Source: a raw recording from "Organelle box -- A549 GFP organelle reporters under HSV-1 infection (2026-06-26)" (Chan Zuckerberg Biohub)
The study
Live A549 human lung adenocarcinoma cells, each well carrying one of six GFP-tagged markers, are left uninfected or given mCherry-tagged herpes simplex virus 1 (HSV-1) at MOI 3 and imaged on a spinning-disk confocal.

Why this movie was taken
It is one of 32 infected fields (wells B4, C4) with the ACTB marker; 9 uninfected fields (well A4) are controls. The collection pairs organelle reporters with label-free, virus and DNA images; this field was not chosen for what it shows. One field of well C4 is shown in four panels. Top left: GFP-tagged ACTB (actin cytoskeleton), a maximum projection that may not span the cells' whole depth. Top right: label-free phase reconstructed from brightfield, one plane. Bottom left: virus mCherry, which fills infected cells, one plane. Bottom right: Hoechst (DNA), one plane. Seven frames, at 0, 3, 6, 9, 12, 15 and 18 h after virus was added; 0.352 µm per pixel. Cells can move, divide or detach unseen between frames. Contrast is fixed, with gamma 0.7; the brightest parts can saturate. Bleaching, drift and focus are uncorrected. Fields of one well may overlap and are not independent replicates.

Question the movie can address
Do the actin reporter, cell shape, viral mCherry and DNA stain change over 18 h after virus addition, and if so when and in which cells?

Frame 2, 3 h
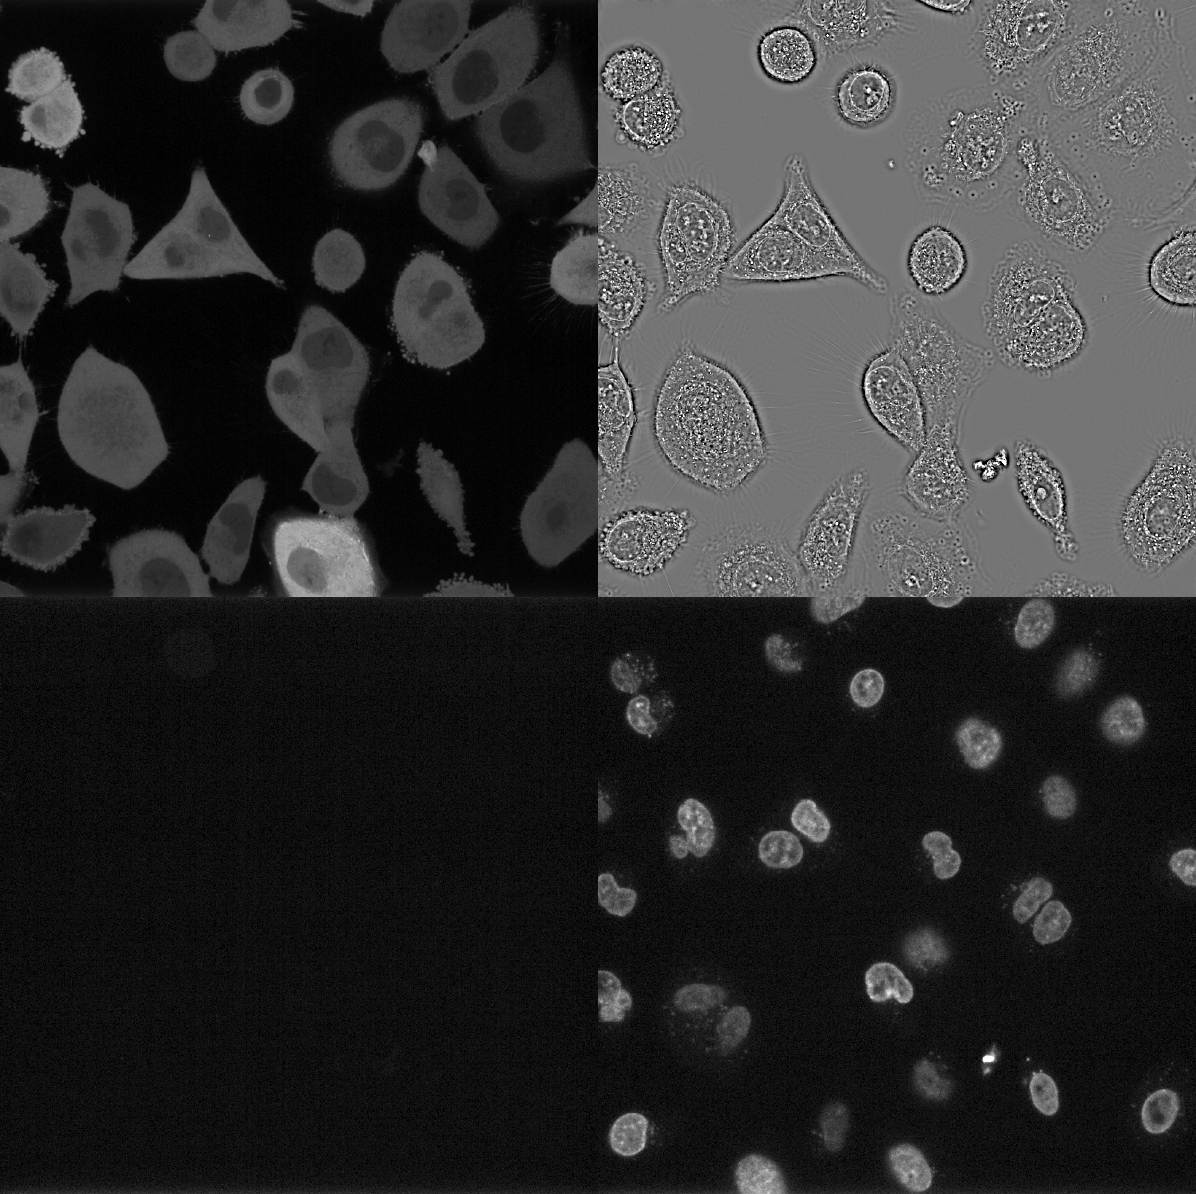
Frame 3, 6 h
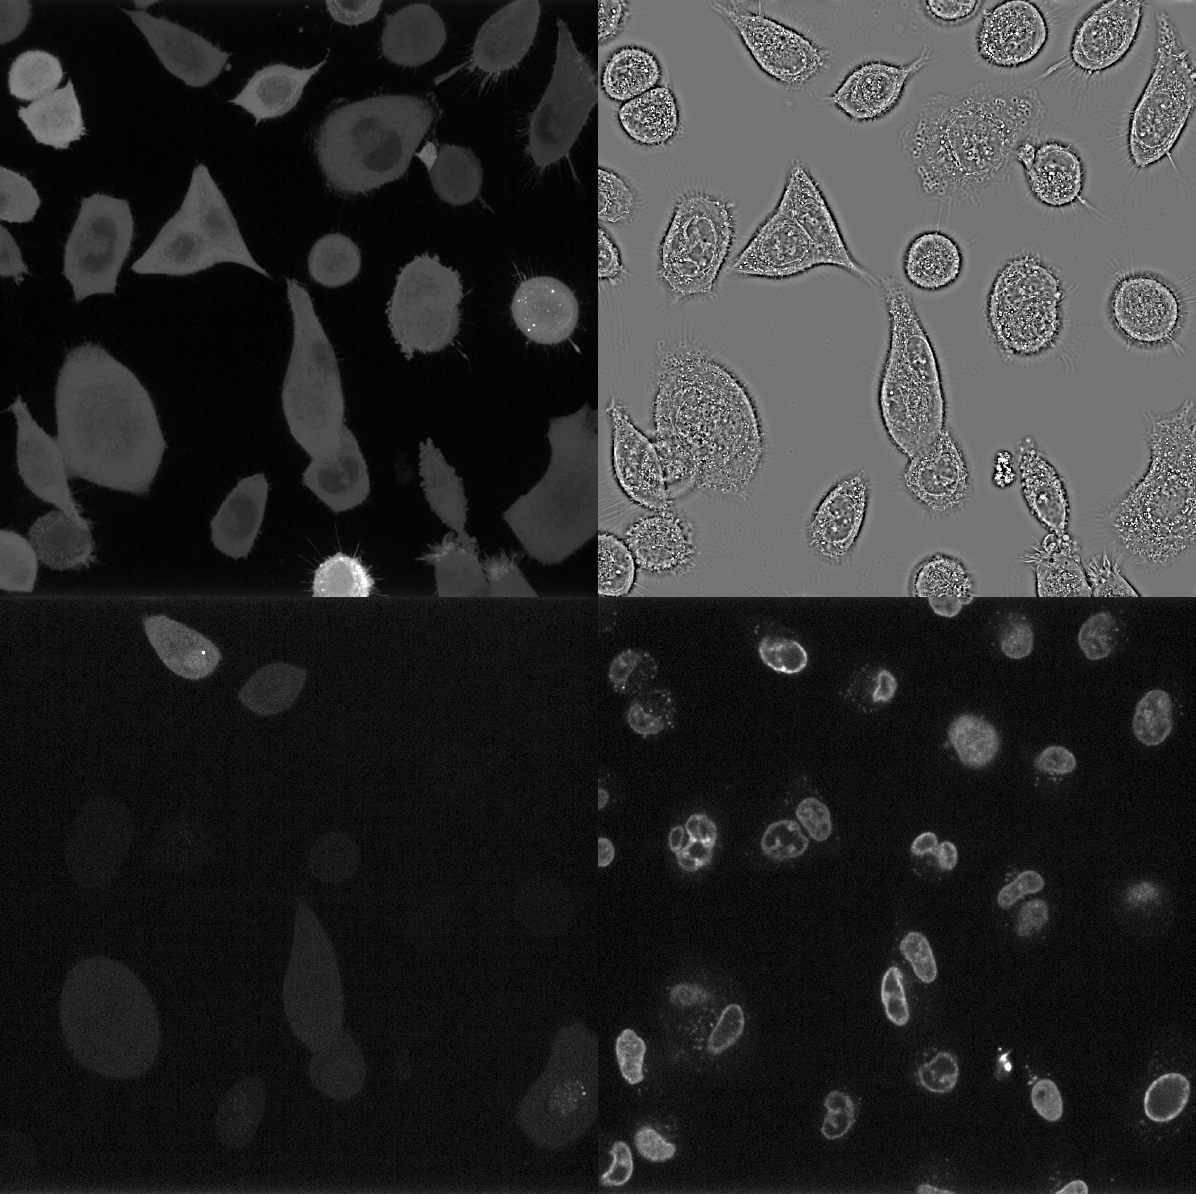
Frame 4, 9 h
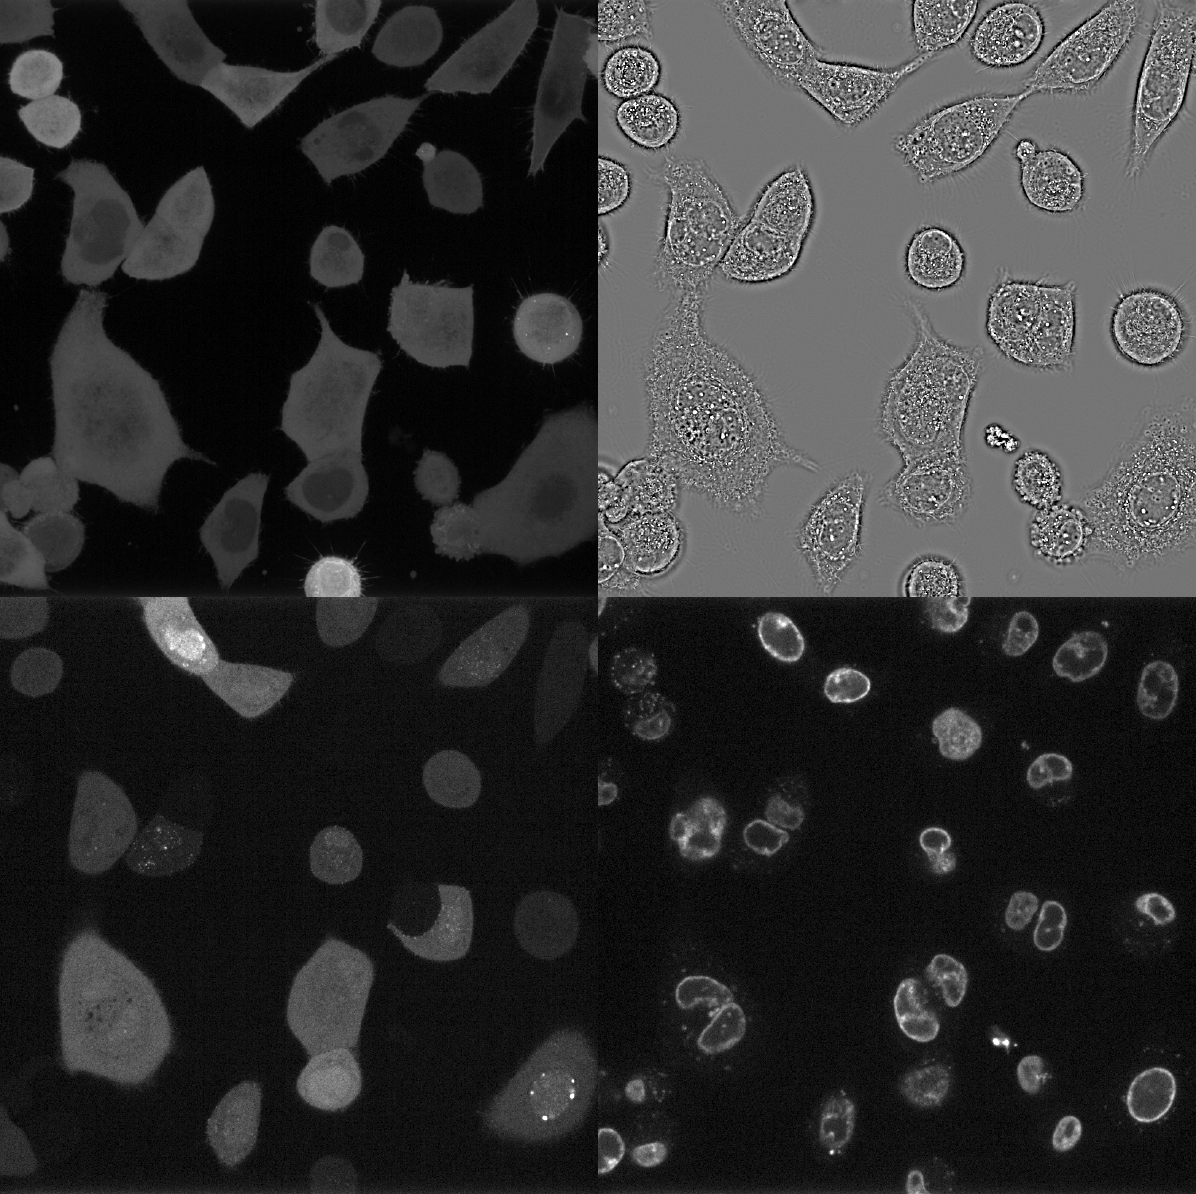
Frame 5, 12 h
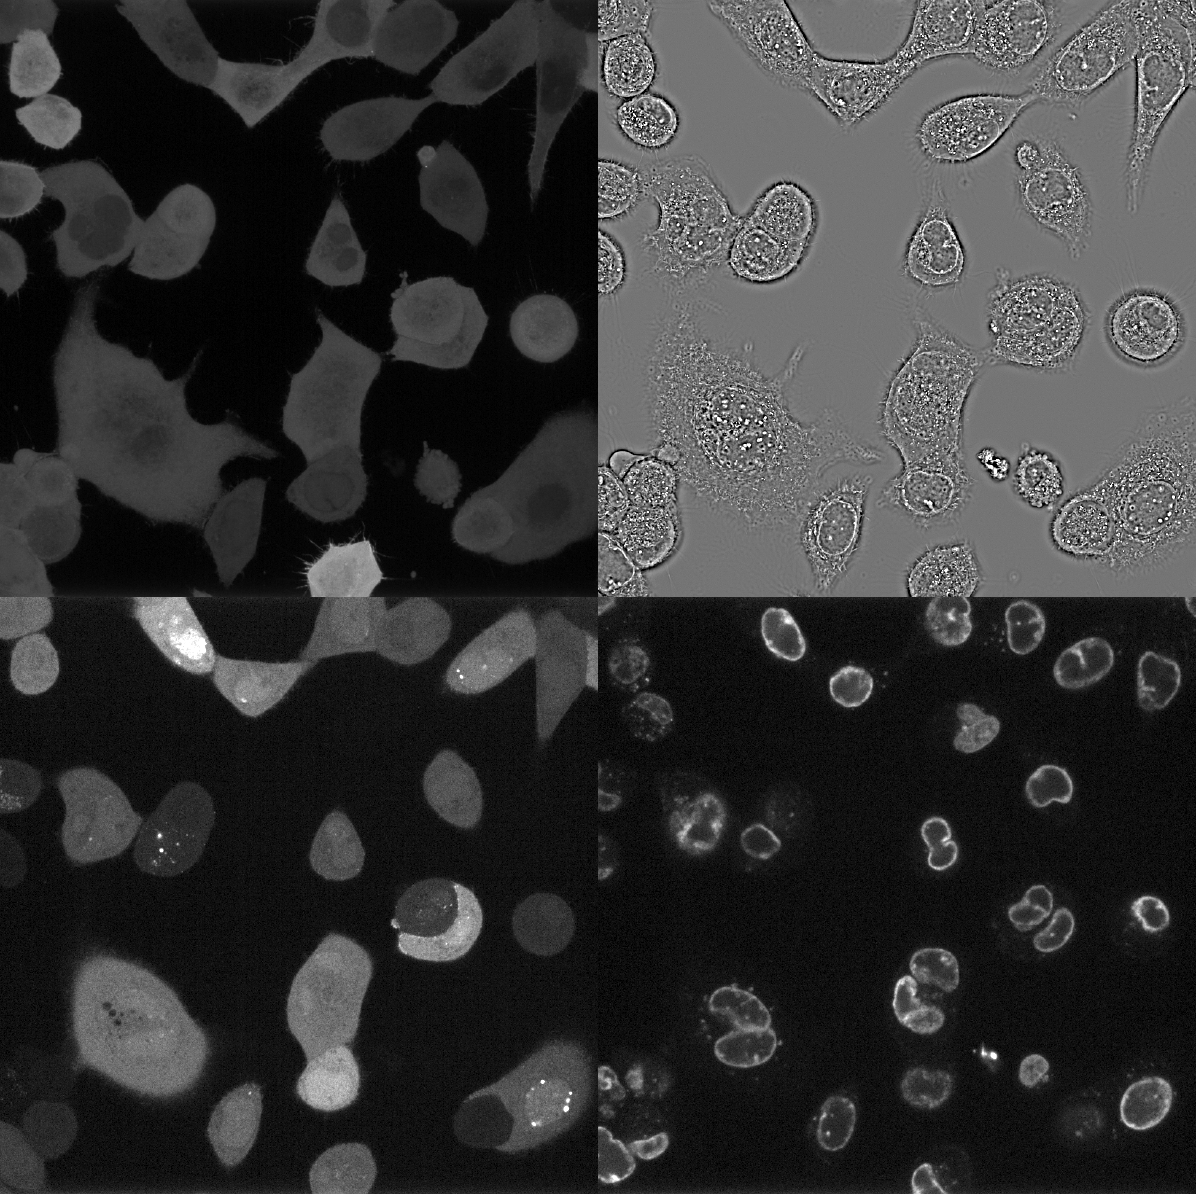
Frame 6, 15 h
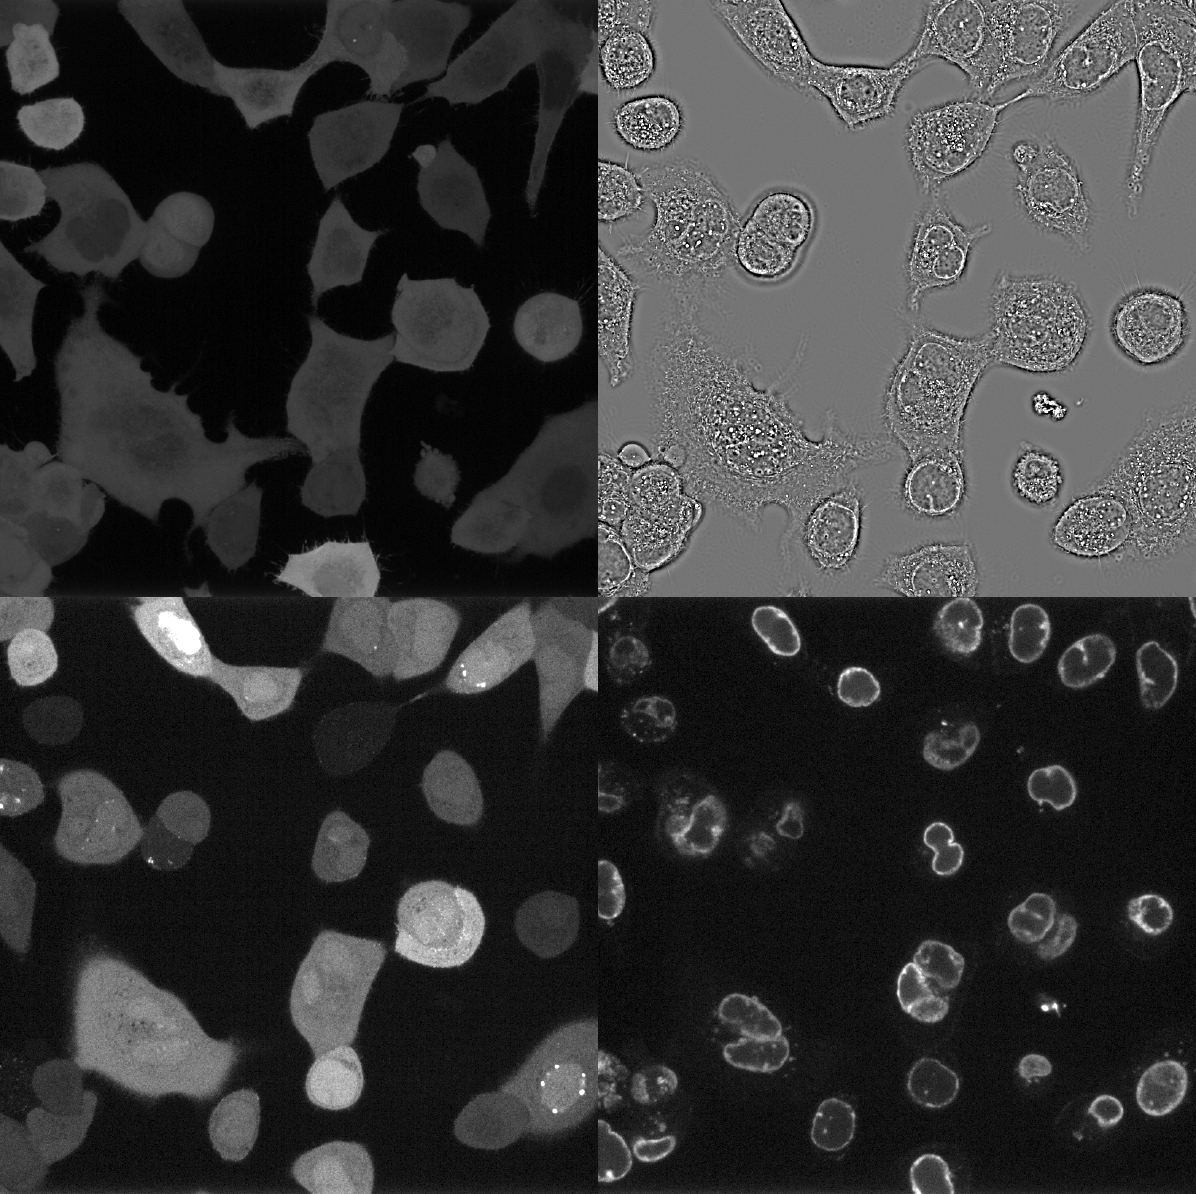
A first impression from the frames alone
Early contraction is a transient phase that infected cells leave while viral expression rises. Seen: cells retract at 3-6 h, mostly without detectable mCherry, then many respread at 9-15 h as mCherry increases. HSV-1 is usually described as driving progressive rounding, so rounding would be expected to deepen with viral protein. Here it comes first and partly reverses. Inference: an early adhesion or contractility signal (entry signalling, tegument delivery, an inoculum component or medium change) may decay or be overridden later. Uninfected fields described in the notes do not contract, but an inoculum-only effect is not excluded.

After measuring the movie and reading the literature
Infected cells shrink early, then many partly respread
After herpes virus is added, these lung cells pull in over about the first 3 to 9 hours and then most of the cells followed, but not all, partly spread again while viral fluorescence rises; uninfected cells only spread, but whether the virus itself causes either step is untested.

What could not be tested comes first. There is no documented mock inoculum, no inactivated virus and no inhibitor, so the cause of the shape change is open. The one timing test available, mCherry onset against time of minimum area, was not significant (rho 0.57, p 0.055; 0.27 without two late cells; 0.40, p 0.19 before hand correction).

The observation itself holds. A549 cells are flat when virus is added, retract by 3-6 h, many into round refractile bodies, and from 9 h many flatten and put out processes again. The actin-reporter footprint falls from 0.57 to 0.33 of the panel at 6 h and returns to 0.44 at 15 h. In 9 of 12 tracked objects area regrew at least 20% after the minimum, kept in 8 of 12; so the cells that respread include those that contracted. Three did not: one stayed round, one pair shrank to 18 h while mCherry rose, one pair stayed compact. Recovery is partial, so 'leave the phase' is too strong.

Could the display have made this? GFP is a projection that may miss depth, and the 0 h frame has blur haloes, which may enlarge its area. But single-plane phase, which is not projected, gives 0.77, 0.50 and 0.60 at 0, 6 and 15 h, and GFP dimming would hide a rebound. Frames 3 h apart cannot show brief events, and mCherry is a single plane, so onset is approximate.

Contraction is present in 4 of 4 infected movies from two wells; rebound is clear in three and slight in B4_14. Two uninfected movies from one well only expand. Against a general claim: automatic tracks in well B4 show no per-cell regrowth (1.01 and 0.93, n=2), so the per-cell count applies to the main field only.

The interpretation is partly supported. At the minimum, mCherry was near background in 7 of 12 objects and already visible in 5, so early viral expression could be the trigger as well as entry or inoculum. Staggered minima argue against a single medium shock. mCherry level predicts neither area nor circularity, and swelling or clumping may supply part of the regained area.

The nearest paper opened, PMC7948757, places HSV-1 rounding in fibroblasts at the late-gene stage. PMC5215335 links pUL7-pUL51 to focal-adhesion stability, and PMC13431605 reports biphasic F-actin. What remains new is early contraction with partial regrowth of the same cells. The search was limited and ended by quota.

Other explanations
1. Inoculum, medium or handling effect with recovery, about 25-30%: fits early onset and decay; the record does not say that uninfected wells were mock-treated. Against: staggered minima and late contraction of F and B. Not excluded.
2. Swelling, fusion or overlap rather than adhesive respreading as the main source of rebound, about 20% (compatible with either cause of contraction): nuclear label area rises 1161 to 1702 px from 6 to 18 h and cells clump. Against: E and G singly regain angular outlines and processes; D gains area too.
3. Focus, projection or threshold artefact, under 5%: see full report; single-plane phase gives the same course.
4. Mitotic rounding, under 5%: rounding is widespread and lasts several frames; controls show only isolated mitoses.
5. Loss of round cells or immigration, about 5% as main cause: individually followed cells recover.
Not mutually exclusive.

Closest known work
Nearest: PMC7948757 (opened at passages). In HSV-1-infected HFF fibroblasts rounding usually starts at late-gene stage 3 and is marked at stage 4, varying between cells. Same: shape tied to infection. Left as new: contraction at 3-9 h in A549, often before the reporter, with later partial regrowth of the same cells.
PMC5215335 (opened): pUL7-pUL51 stabilises focal adhesions; mutants are smaller and rounder at 8-16 h. Same: viral products maintain attachment, a possible basis for recovery. Differs: fixed fibroblasts, no contraction-then-respreading course.
PMC13431605 (opened): US3-dependent biphasic F-actin in Neuro-2A, +47% at 6 h, -46% at 12 h. Differs: phalloidin intensity, not cell area. It cites Xiang 2012 (cofilin-1, neuronal cells), not opened.
PMC10374626 (opened): single-cell HSV-1 states including A549; cell size does not correlate with viral gene expression, as; no contraction time course in the passages read.

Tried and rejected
Automatic one-to-one component tracking: few isolated cells. For 6->15 h, ratios were 1.88, 1.83, 1.08 in main, 1.29 and 1.18 in C4_9, 1.01 in B4_12, 0.93 in B4_14: so 4 of 7 grew over 10%, none of them in well B4. This weakens any per-cell claim for B4. Point-seed watershed failed on many cells; larger seeds helped but some frames still failed. Area per nucleus was not relied on: it stayed near 311-351 um2 in main after 6 h, with only a weak rebound, and nuclei are over-split. mCherry vs area or circularity: nothing found, small samples, low power. Two last searches were refused by quota.

